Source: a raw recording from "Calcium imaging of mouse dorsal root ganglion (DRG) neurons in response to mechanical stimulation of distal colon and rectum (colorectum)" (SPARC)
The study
The authors image whole mouse DRGs ex vivo, still connected to the colorectum, while stimulating it mechanically (distension, mucosal shear) and chemically, to characterise colorectal sensory neurons and locate them among ganglia.

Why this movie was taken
It is one of many routine recordings, not chosen for its content. It shows the L6 DRG of a female mouse (18.5 weeks, zymosan group, not explained in the record). VGLUT2 sensory neurons express the calcium sensor GCaMP6f (brighter when calcium rises); widefield. Only a small share of a ganglion's neurons serve the colon. The stimulus, read from the file name, is fluid flow along the mucosa; onset times are not recorded. Top: fluorescence, reduced in size. Bottom: same field, aligned, each spot's rise over its baseline relative to its surroundings (black none, white 4%), lightly smoothed; it hides field-wide changes, and focus shifts, movement or debris can light it up; rings or crescents are probably dust. 175 frames over about 35 s (timing inferred from this mouse's other recordings), one frame in 12 kept, so brief events can be missed. Scale unknown.

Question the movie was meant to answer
Do any neurons in this ganglion change calcium during mucosal shear and, if so, which, when and for how long?

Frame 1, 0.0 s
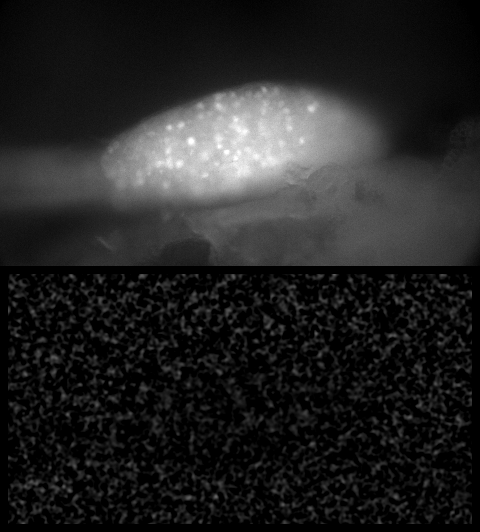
The L6 ganglion holds the cell bodies of sensory neurons, each sending one axon branch out to the body and another into the spinal cord; it tapers at one end into a dim, out-of-focus trunk, probably nerve or root. A minority of these neurons innervate the colorectum. Known from other work, flow along the mucosa can deform their endings and open mechanically gated channels. If the depolarization reaches threshold, spikes travel centrally and also invade the soma, where voltage-gated channels admit calcium and GCaMP6f brightens within a fraction of a second, then fades over about a second or more as calcium is cleared. A soma signal therefore reports firing from a distant ending, and the experiment asks which somata do this during shear.

At this moment no neuron shows a calcium rise: the change map holds only fine grain, no stronger over the ganglion than over the empty bath. Dozens of VGLUT2 somata are resolved as bright spots over a haze from deeper cells, while the opposite end looks smooth, perhaps because its cells lie out of focus or are fewer. Standing brightness mixes sensor level, depth and resting calcium, so the brightest somata are not necessarily active. Whether flow has begun is unknown.

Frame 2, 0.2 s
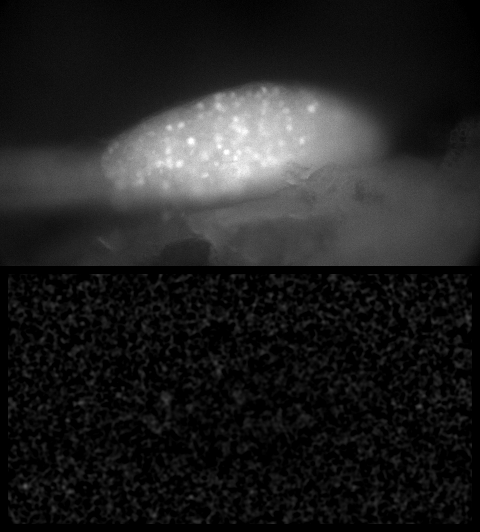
The ganglion remains quiet: no soma shows a calcium rise that can be separated from noise. Two faint patches appear among the neurons toward the trunk end, but they are weak and diffuse, and a comparable speck lies off the ganglion where there are no resolved somata, so they don't count as firing. If spikes were invading those cells, GCaMP6f should brighten further or stay raised over the next few frames, since it decays more slowly than the 0.2 s between them. The overall grain is weaker than before, including over the bath, which points to imaging noise rather than calcium falling in the neurons.

This short silence can't yet distinguish flow that has not started from endings kept below threshold, or from a field with few colorectal neurons in focus. It mainly provides an early resting reference for later responses.

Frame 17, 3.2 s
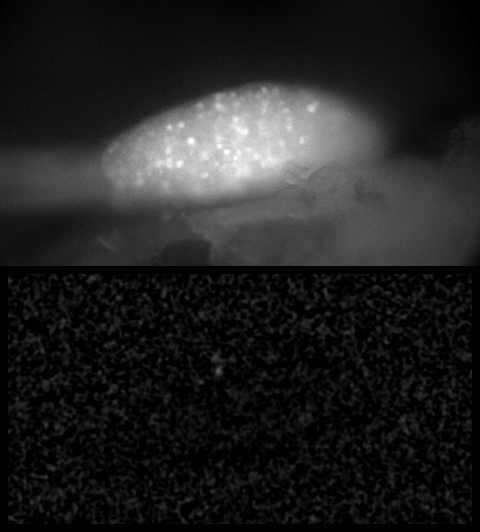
Most of the ganglion is still at rest, but two neighbouring somata near its free edge, about midway along, are now the best candidates for weak activity. A compact patch lies over one of these cells, among the brightest resolved, and a fainter one over the other, at about 1% on the change map. The first cell is raised early on, sinks toward the grain near 1.6 s, is back by about 2.2 s and stays near 1–1.2% since, so this is a waxing and waning signal, not one clean transient. Occasional spikes invading these somata, each adding a little calcium, could produce it. A focus or position shift is less likely, because the somata stay equally sharp and the ganglion holds its position to within a few percent of a soma's width.

The patch toward the trunk end passes the test I set for it: it builds to about 1% by 0.8 s, stays raised for about a second and is gone by about 1.6 s. A few spikes could give that course, so it may have been a weak calcium rise, though still close to noise.

A larger rise confined to one of these cells, with a GCaMP6f-like decay, would favour firing. Even then, without a known flow onset, it couldn't be assigned to shear.

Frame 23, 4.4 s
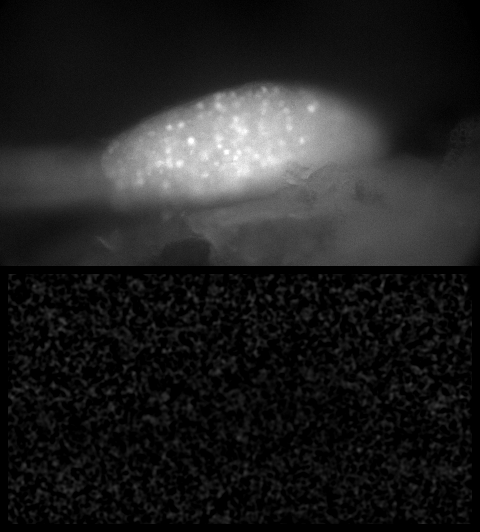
The brighter of the two edge somata loses its calcium signal after about two seconds near 1%, and never develops the larger rise that would have marked clear firing. It peaks at about 1.3% at 3.4 s, holds near 1% to 4.2 s and is down to about 0.7%, nearly in the grain, at 4.4 s, while its neighbour falls back to noise after about 3.4 s.

Such a fall is not much faster than calcium clearance allows: in other DRG recordings the signal after a spike decays with a time constant near 0.7 s, with the slower sensor GCaMP6s (PMC5898788). Spaced spikes that then stop would fit. The ganglion jolts by a few percent of a soma's width at 4.4 s, which may deepen the last step, but the tissue keeps its sharpness and an equally bright neighbouring soma does not wax and wane with it. Weak firing in this one cell is now the better explanation, without being proven.

A second speck appears over a soma near the opposite edge, beside the connective tissue, at about 0.9% around 3.6–3.8 s, and is close to the grain again by 4.2 s. It needs to recur to count. No neuron can yet be called shear-responsive.

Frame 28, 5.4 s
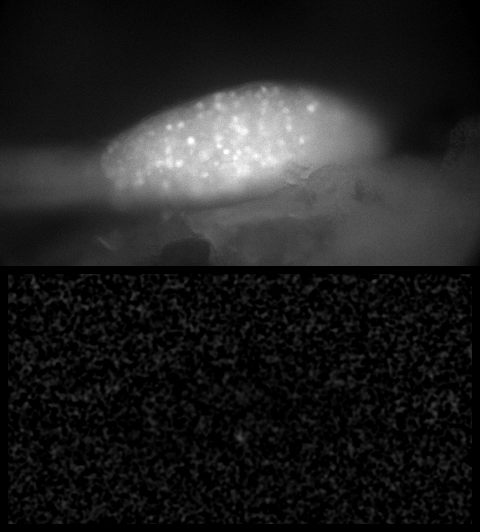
One soma near the edge beside the connective tissue now becomes the main candidate for weak activity. Its patch, first seen around 3.6–3.8 s, never quite sinks away: it stays at about 0.7% from 4.6 s and climbs to about 0.9% at 5.4 s. Random noise would not keep returning to one cell.

Sparse, repeated spikes could do this, each adding calcium before the last has cleared. A single strong burst fits poorly, since GCaMP6f would jump and then decay. Slow focus drift would look similar, but the somata and the adjoining tissue keep the same sharpness, and the other bright cells nearby do not brighten with it. The ganglion slips by a few percent of a soma's width at about 5.4 s, after the signal had already built up, so displacement did not start it. A faint, diffuse patch over another bright cluster in mid-ganglion is too weak to count.

The earlier edge pair stays quiet, so no sustained response developed there. Further growth confined to this soma, followed by decay, would favour firing.

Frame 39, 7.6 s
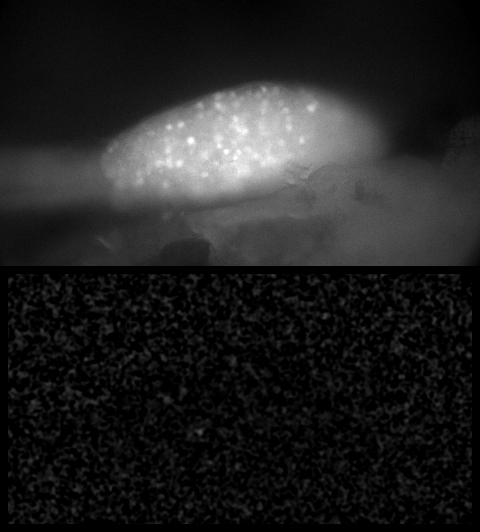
The soma beside the connective tissue behaves as a small calcium transient should in part: its patch strengthens to about 1.2% at 5.8 s, weakens through 6.2 and 6.4 s, lingers at about 0.85% to 6.8 s and is lost in the grain by 7.2 s. A fade over about a second suits GCaMP6f as the cell clears calcium after a few spikes, and its confinement to one spot favours this neuron over any earlier candidate. The gradual build-up would need several spaced spikes rather than one burst. The ganglion slipped slightly near 5.4 s, just before the peak, but it then stayed in its new position while the signal fell away, and sharpness did not change, so neither displacement nor focus explains the fade. At little more than 1%, I'd call it possible weak firing, not a shear response.

A second soma-sized patch emerges in a different part of the neuron field, nearer the trunk end. It climbs out of the grain from about 7.2 s to about 0.9% at 7.6 s, fast enough for GCaMP6f; whether it persists will show if this neuron is active. Elsewhere the neurons remain quiet.

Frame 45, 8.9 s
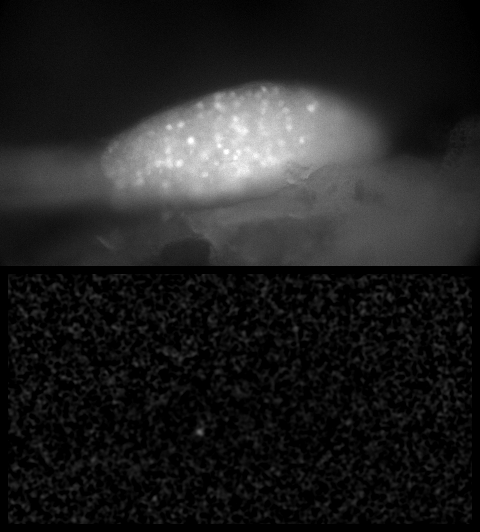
One neuron toward the trunk end, in the half of the ganglion nearer the connective tissue, now shows the most convincing calcium rise so far. Its patch stays at one spot in every frame from 7.6 s, reaches about 1.2% by 7.8–8.0 s and then holds, strongest at 8.9 s, when its brightest point is about 1.5%. The patch is compact, about soma-sized, and lies where no especially bright cell stands out. The much brighter somata nearby stay quiet and the ganglion keeps both position and sharpness, which argues against movement or a focus shift as the cause; drifting debris remains possible.

A signal held for over a second without decay suggests continued calcium entry, probably from repeated spikes at a low rate that each add calcium before the last is cleared. Haze from other cells would dilute the change, so the true rise may be larger. Sustained firing would fit an ending under steady flow, but spontaneous activity would look the same without a known onset. The earlier candidates remain quiet.

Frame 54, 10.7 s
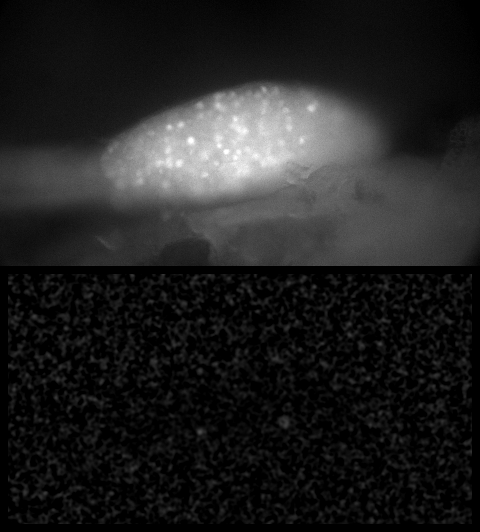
The neuron toward the trunk end is probably clearing calcium faster than it now enters. Its patch is strongest at 8.9 s, weakens unevenly to a smeared trace at 10.1 s, and is still there at about 1% at 10.7 s. Staying at one soma-sized spot for about 3 s, with a build-up and then a slow partial decline, strengthens the case for real firing. The tail is long for GCaMP6f after one burst, so the cell may still fire occasional spikes, though slow calcium clearance or a small focus change could also prolong it.

A second candidate appears farther from the trunk, near the ganglion's border with the connective tissue. A faint patch there at 10.5 s becomes clearer by 10.7 s, at about 1%, broader than the first and over no distinct bright soma. It could be a deeper, blurred neuron starting to fire, but two frames cannot exclude dust or movement at this border. The staggered timing doesn't point to a shared flow onset.

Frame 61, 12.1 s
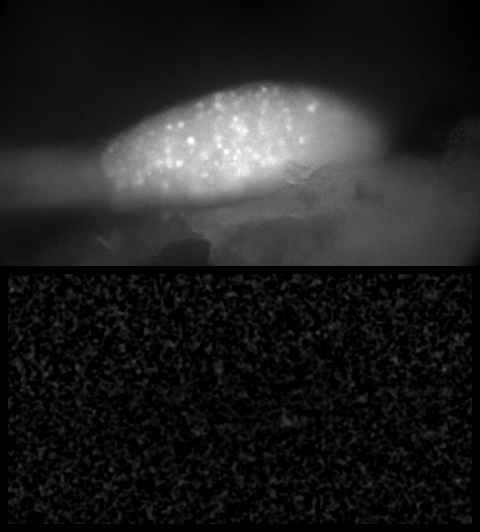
The neuron toward the trunk end stays active longer than its decline suggested. Its soma-sized patch strengthens again to about 1.1% at 11.1 s, holds near 1% to 11.7 s, weakens by 11.9 s and is near the grain, at about 0.6%, at 12.1 s. That makes more than 4 s of raised calcium, too long for GCaMP6f to coast on after one burst, so renewed spikes near 11 s probably kept calcium entering. The last steps suit calcium clearance, though from so weak a signal it is too early to say that firing has stopped.

The candidate at the connective-tissue border grows to about 1.1% at 11.5 s, then declines to about 0.8% by 12.1 s with a broad, irregular outline. The adjoining fold and the ganglion hold still over this time, to about one percent of a soma's width, so rocking tissue does not explain the rise and fall. A deep neuron, blurred by the tissue above it, would look this broad; drifting debris is not excluded. No other neuron joins in, and shear remains unproven as the cause.

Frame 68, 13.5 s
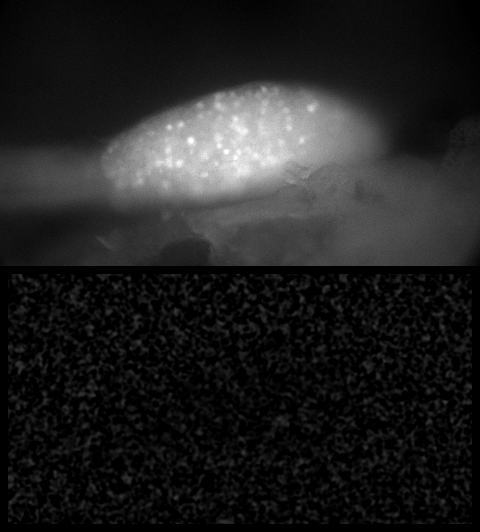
The neuron toward the trunk end takes up calcium once more before going quiet. The same soma-sized spot rises from about 0.6% at 12.3 s to 0.8–0.85% between 12.5 and 13.1 s, then fades to about 0.5%, close to the grain, by 13.5 s. A few further spikes could have topped up its calcium before clearance won, which would stretch weak, intermittent firing over more than 5 s. The final fade takes several tenths of a second, as GCaMP6f should when spikes stop, and the somata and adjoining tissue stay as sharp as before, so defocus is not hiding a tail.

The candidate at the connective-tissue border fades slowly to a faint, broad trace of about 0.5% that is still just visible at 13.5 s. Apart from a one-frame jolt at 12.5 s the fold beside it does not move, so a deep, blurred neuron clearing calcium fits better than rocking tissue, with debris still possible. No new neuron is recruited, and with no flow onset known, this activity could equally be spontaneous.

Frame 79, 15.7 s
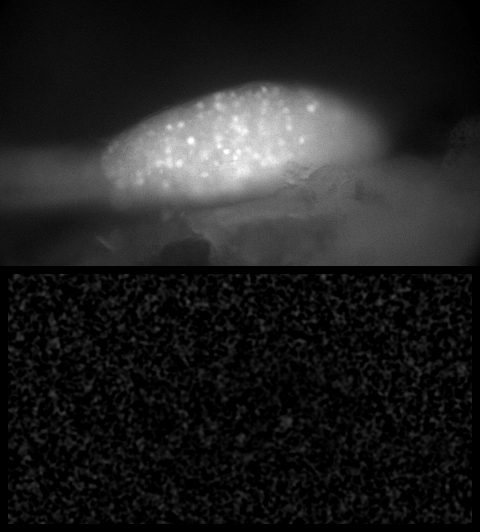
The neuron toward the trunk end now goes to rest: its site sinks into the grain just after 13.5 s and stays there to 15.7 s. Two seconds of silence is longer than GCaMP6f needs to fade after sparse spikes, so its firing, if that is what it was, has probably stopped or become too sparse to detect.

The candidate at the connective-tissue border comes back instead. It is lost in the grain from about 13.9 to 14.5 s, reappears near 14.9 s and stays at about 0.6–0.8% through 15.7 s. Its return to the same spot makes chance noise or drifting debris less likely, and a blurred, deeper neuron firing intermittently would do this. The adjoining fold keeps its position and sharpness meanwhile, so rocking tissue is a poor explanation.

The brighter soma of the early edge pair also rises again, to about 0.8% from 14.3 to 15.1 s, then falls back. A cell that repeatedly gains and clears a little calcium would fit sparse, spontaneous spikes better than one response to flow, although this return is only just above noise.

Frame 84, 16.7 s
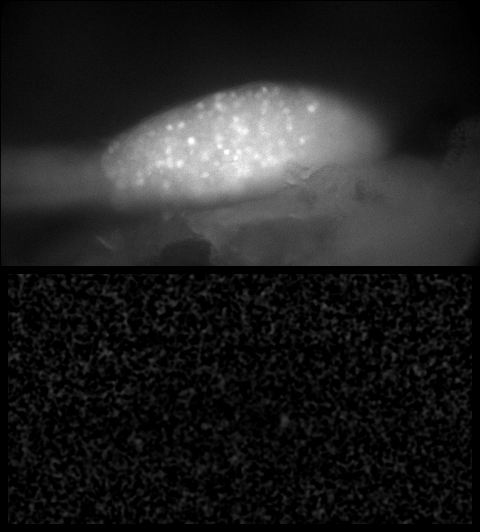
The candidate at the connective-tissue border neither builds nor clears. Its patch stays at the same spot, sinks to about 0.5%, near the grain, around 16.3 s, and is faintly visible again at about 0.75% at 16.7 s. If it is a blurred neuron, sparse spikes would have to keep replacing the calcium it clears. The whole preparation slips by a few percent of a soma's width just after 15.7 s, yet the patch neither jumps nor vanishes with that step, which counts against displacement as its source.

A weak, soma-sized patch appears over a resolved soma toward the trunk end, in the half nearer the connective tissue, and recurs at one place from 16.3 to 16.7 s at about 0.7%. It lies many soma widths nearer the trunk than the earlier trunk-end neuron, so it is a different cell and not that one resuming. At this size it needs to persist or grow to count. The other neurons stay near rest, with no coordinated recruitment.

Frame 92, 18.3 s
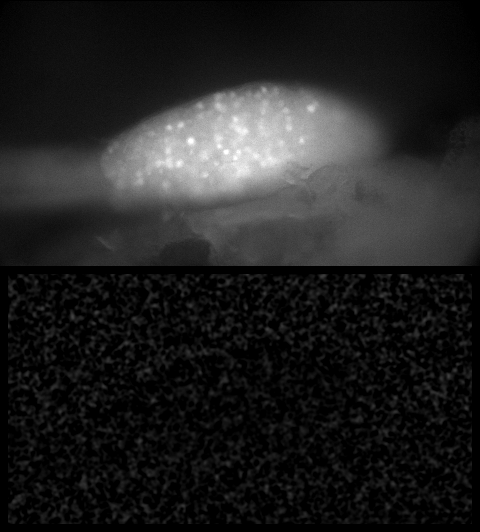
The ganglion drifts back toward rest, and neither remaining candidate develops into a sustained calcium response. The weak patch over the soma nearest the trunk does not grow: it hovers at about 0.5–0.7%, barely above the grain, through 18.3 s. That could be the last of a little calcium in that cell, but it is too weak to call firing. The candidate at the connective-tissue border sinks into the grain by about 17.3 s and does not return by 18.3 s. A deep neuron that stopped firing would fade like this, and the fold beside it holds its position and sharpness, apart from one brief jolt at 16.7 s, so nothing shows a settling fold.

By 18.1 to 18.3 s a faint arc follows part of the ganglion's free edge, barely above the grain. A line along the margin, rather than over a cell body, doesn't point to a neuron, and the somata are no less sharp than before.

If flow is under way, it is not producing detectable ongoing firing in the neurons in focus. Without a known onset, this quiet could equally be an unstimulated period.

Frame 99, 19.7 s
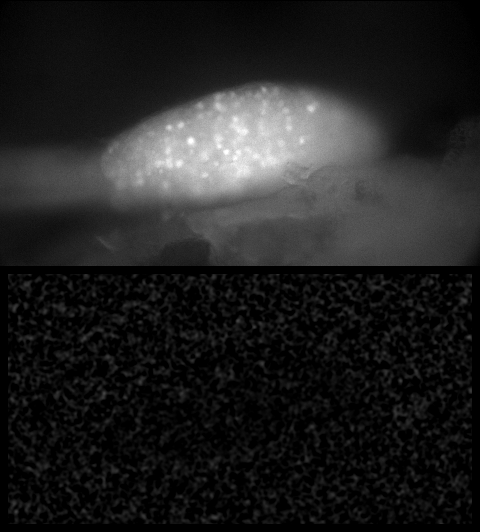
The ganglion stays at rest: no soma shows a clear calcium rise that holds its place, and none of the earlier candidates resumes. The weak patch over the soma nearest the trunk is gone by 18.9 s. The grain over the neuron field is finer than over the bath, so a compact, lasting rise of about 1% in a focused cell should have stood out. Brief single spikes, or firing in deep cells diluted by haze, could still be missed.

The faint arc along the free edge is gone by about 18.7 s without a soma lighting up, so it marked no neuron. The ganglion and the fold beside it hold still and keep their sharpness throughout, so defocus is not hiding a response. A weak, diffuse cluster near 19.5 to 19.7 s lies beyond the smooth end, where no somata are resolved, and is no evidence of neuronal activity.

This adds more than a second to the quiet spell, which could reflect either absent flow or endings that stay below threshold.

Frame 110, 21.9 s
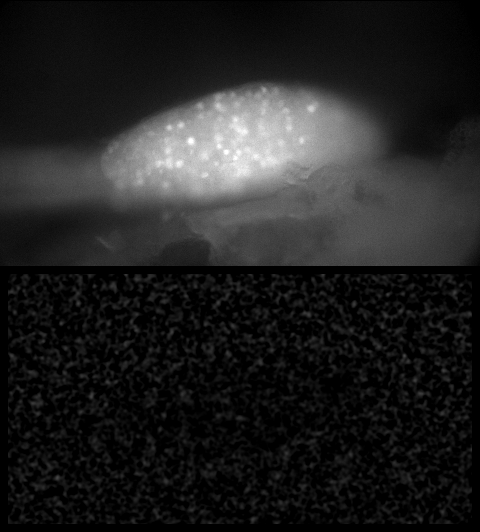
The ganglion remains close to rest, but two sites near its free edge depart slightly from it. The brighter soma of the early edge pair rises to about 0.8% at 20.3–20.5 s and is back in the grain by 20.9 s. A rise and fall within about a second suits one or a few spikes, and this is the same cell that waxed and waned in the opening seconds. A second, separate site farther along that edge holds at about 0.6% from 19.7 to 21.9 s. This is at the limit of the noise, but it stays at one place and stands above its own earlier level, so a very slow calcium gain may be starting there.

Weak patches over the trunk-end neurons at 21.9 s are no stronger than the grain over the bath. The earlier trunk-end neuron and the border candidate both stay silent.

The somata and the neighbouring fold keep nearly the same sharpness, so defocus is unlikely to be hiding a moderate response in the resolved cells. This argues against strong sustained firing in these neurons. It says less about endings that fire briefly and adapt, because one or two spikes could stay within the noise. Absent flow, subthreshold endings, or few colorectal neurons in focus would all look the same.

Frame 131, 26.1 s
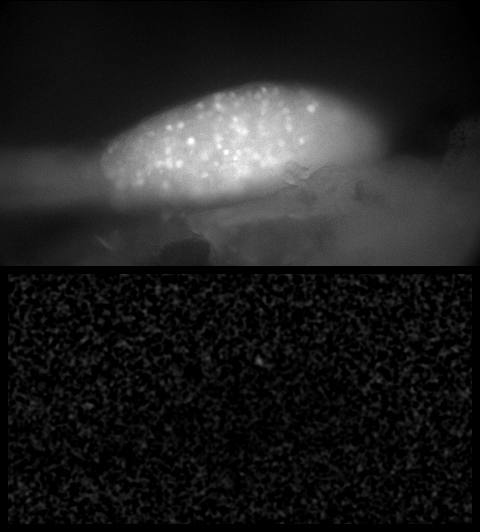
A neuron or small group near the ganglion's free edge, about midway along, takes up calcium slowly. The trace of about 0.6% already there at 21.9 s grows to about 0.9–1% by 23.3–23.7 s and to about 1.2% by 26.1 s, with its brightest point near 1.5%, in one place among closely packed somata. Repeated sparse spikes could do this, each adding calcium before the last has cleared; a single burst would have jumped and then faded. A build-up over several seconds is slow even so, and a slow drift in that cell's resting calcium would look the same.

The early edge pair is not the source: it lies several soma widths away along the same edge. Its brighter cell shows its own short rise, to about 0.9% at 23.3–23.5 s and gone by 23.9 s, the brief course expected of one or a few spikes.

The patch is somewhat wedge-shaped at a steep brightness edge, but the ganglion holds its position apart from a one-frame jolt near 24.4 s, its sharpness is unchanged, and the rise has no dark partner beside it as a shifted bright cell would have. That favours a cell over displacement. No other neuron joins in. Decay at GCaMP6f speed would strengthen the case for firing, though not for shear as its cause.

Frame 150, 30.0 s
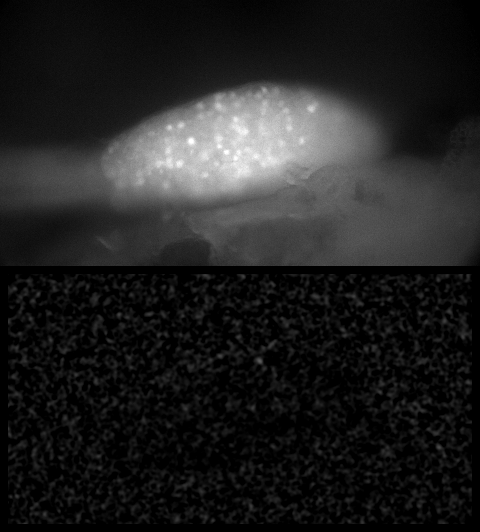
The neuron or small group near the free edge keeps its raised signal but neither builds nor clears it. The patch holds one site at about 1–1.2% from 26.1 to 30.0 s, with a shallow dip to about 0.8% around 29.2 s. From 23.3 s this makes more than six seconds, the longest episode so far. GCaMP6f could not coast that long after one burst, so a neuronal source would need repeated spikes to balance calcium clearance, as a slowly adapting ending or spontaneous firing could provide.

The tissue itself supplies a test: at about 27.4 s the whole ganglion slips by a few percent of a soma's width, and the patch barely changes. A displacement at this bright, crowded edge should have made it jump, so movement is a poorer explanation than a lasting calcium change in one place. Faint streaks near the patch at 29.4 and 30.0 s follow the margin, where the slip does begin to show, and need not share its cause. The missing decay still leaves a slow drift in resting signal possible. The other neurons stay at rest, with no shared recruitment to mark a shear response.

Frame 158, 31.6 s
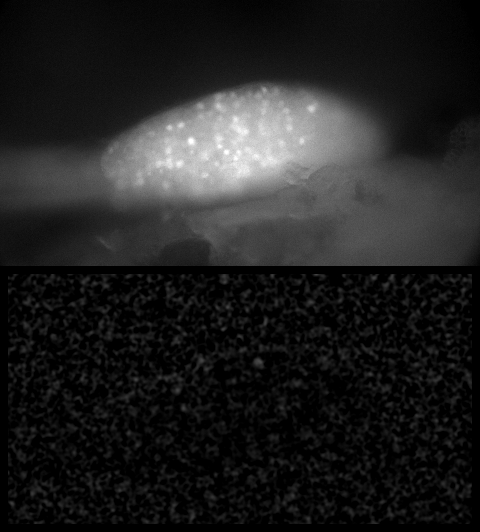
The neuron or small group near the free edge still neither builds nor clears its calcium signal, which now spans more than eight seconds at a level near 1%. The patch stays at one site in every frame from 30.0 to 31.6 s, reaches about 1.25% at 30.8 s and is rounder, closer to the footprint of a soma. If this is firing, spikes must keep arriving often enough to balance calcium clearance, as a slowly adapting ending or a spontaneously active neuron could provide.

Faint mottling gathers along the free margin toward the trunk by 31.4–31.6 s. It follows the boundary rather than cell bodies and strengthens gradually since the slip near 27.4 s, so slight displacement of the margin is its likely cause, and it doesn't count as new neurons. The patch does not strengthen with it, which keeps the two apart, although a lasting displacement at this crowded edge can't be wholly excluded. No other neurons are recruited, and shear remains unproven as the cause.

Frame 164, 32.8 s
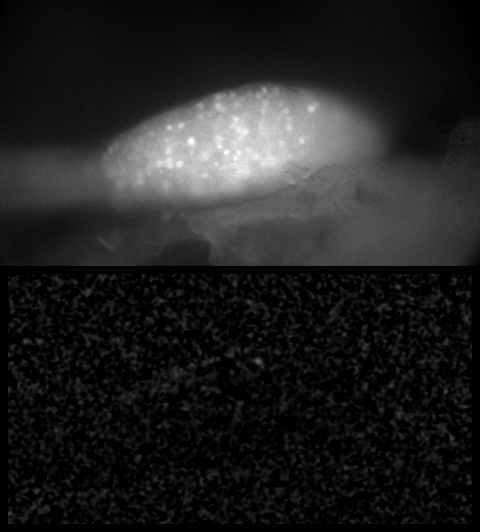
The neuron or small group near the free edge keeps its calcium signal through a brief dip. The patch weakens to about 0.8%, close to the grain, around 32.0 s, returns to about 1% by 32.2 s and reaches about 1.2% at 32.8 s, in the same place. The added signal remains one compact spot about the size of a soma, without the paired bright and dark sides that a shifted bright cell would leave. A cell that fires intermittently would dip and refill like this, but so slow and steady a signal could also be a drift in resting calcium, so firing isn't established.

The mottling along the margin toward the trunk now forms a faint line from about 32.2 s, and weak patches near the candidate belong to it. The line follows the boundary rather than cell bodies and keeps strengthening, so slight displacement of the margin is probably its cause. The candidate does not grow with the line, which is why I keep the two apart. The somata and the fold are as sharp as before, so refocusing is not the explanation. No other neuron shows a separate calcium rise.

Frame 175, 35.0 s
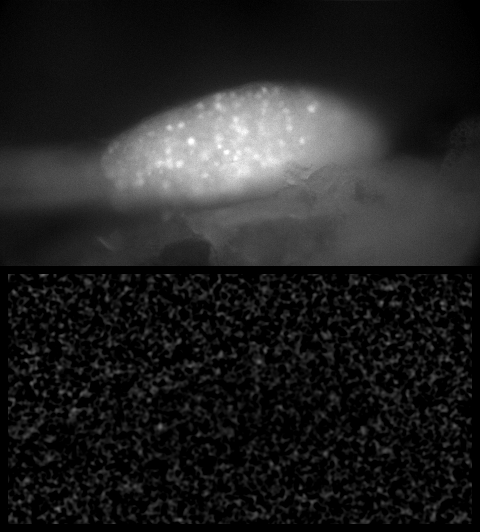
One neuron toward the trunk end, over resolved somata, now shows the most transient-like calcium rise of the recording. Its site is near the grain at 33.2 s, climbs through about 0.9% at 33.6 s to 1.5% at 34.2 s, with its brightest point near 2%, then eases to about 1.25% by 35.0 s without clearing. Spikes invading the soma over roughly a second, followed by the start of calcium clearance, would give this shape, though the slow build means more than one spike. It lies several soma widths nearer the trunk than the neuron active from 7.6 s, so it is a different cell.

The free-margin line persists, but no jolt of the ganglion accompanies the new rise, and the spot stays compact and apart from the margin, favouring firing. The free-edge candidate sinks to about 0.65% by 33.8–34.0 s and then partly recovers, and the brighter soma of the early edge pair may be rising again from 34 s, but grain rises everywhere at 35.0 s, including the bath.

The recording ends with possible weak, staggered firing in a few neurons, no coordinated response, and no known onset to link any of it to shear.

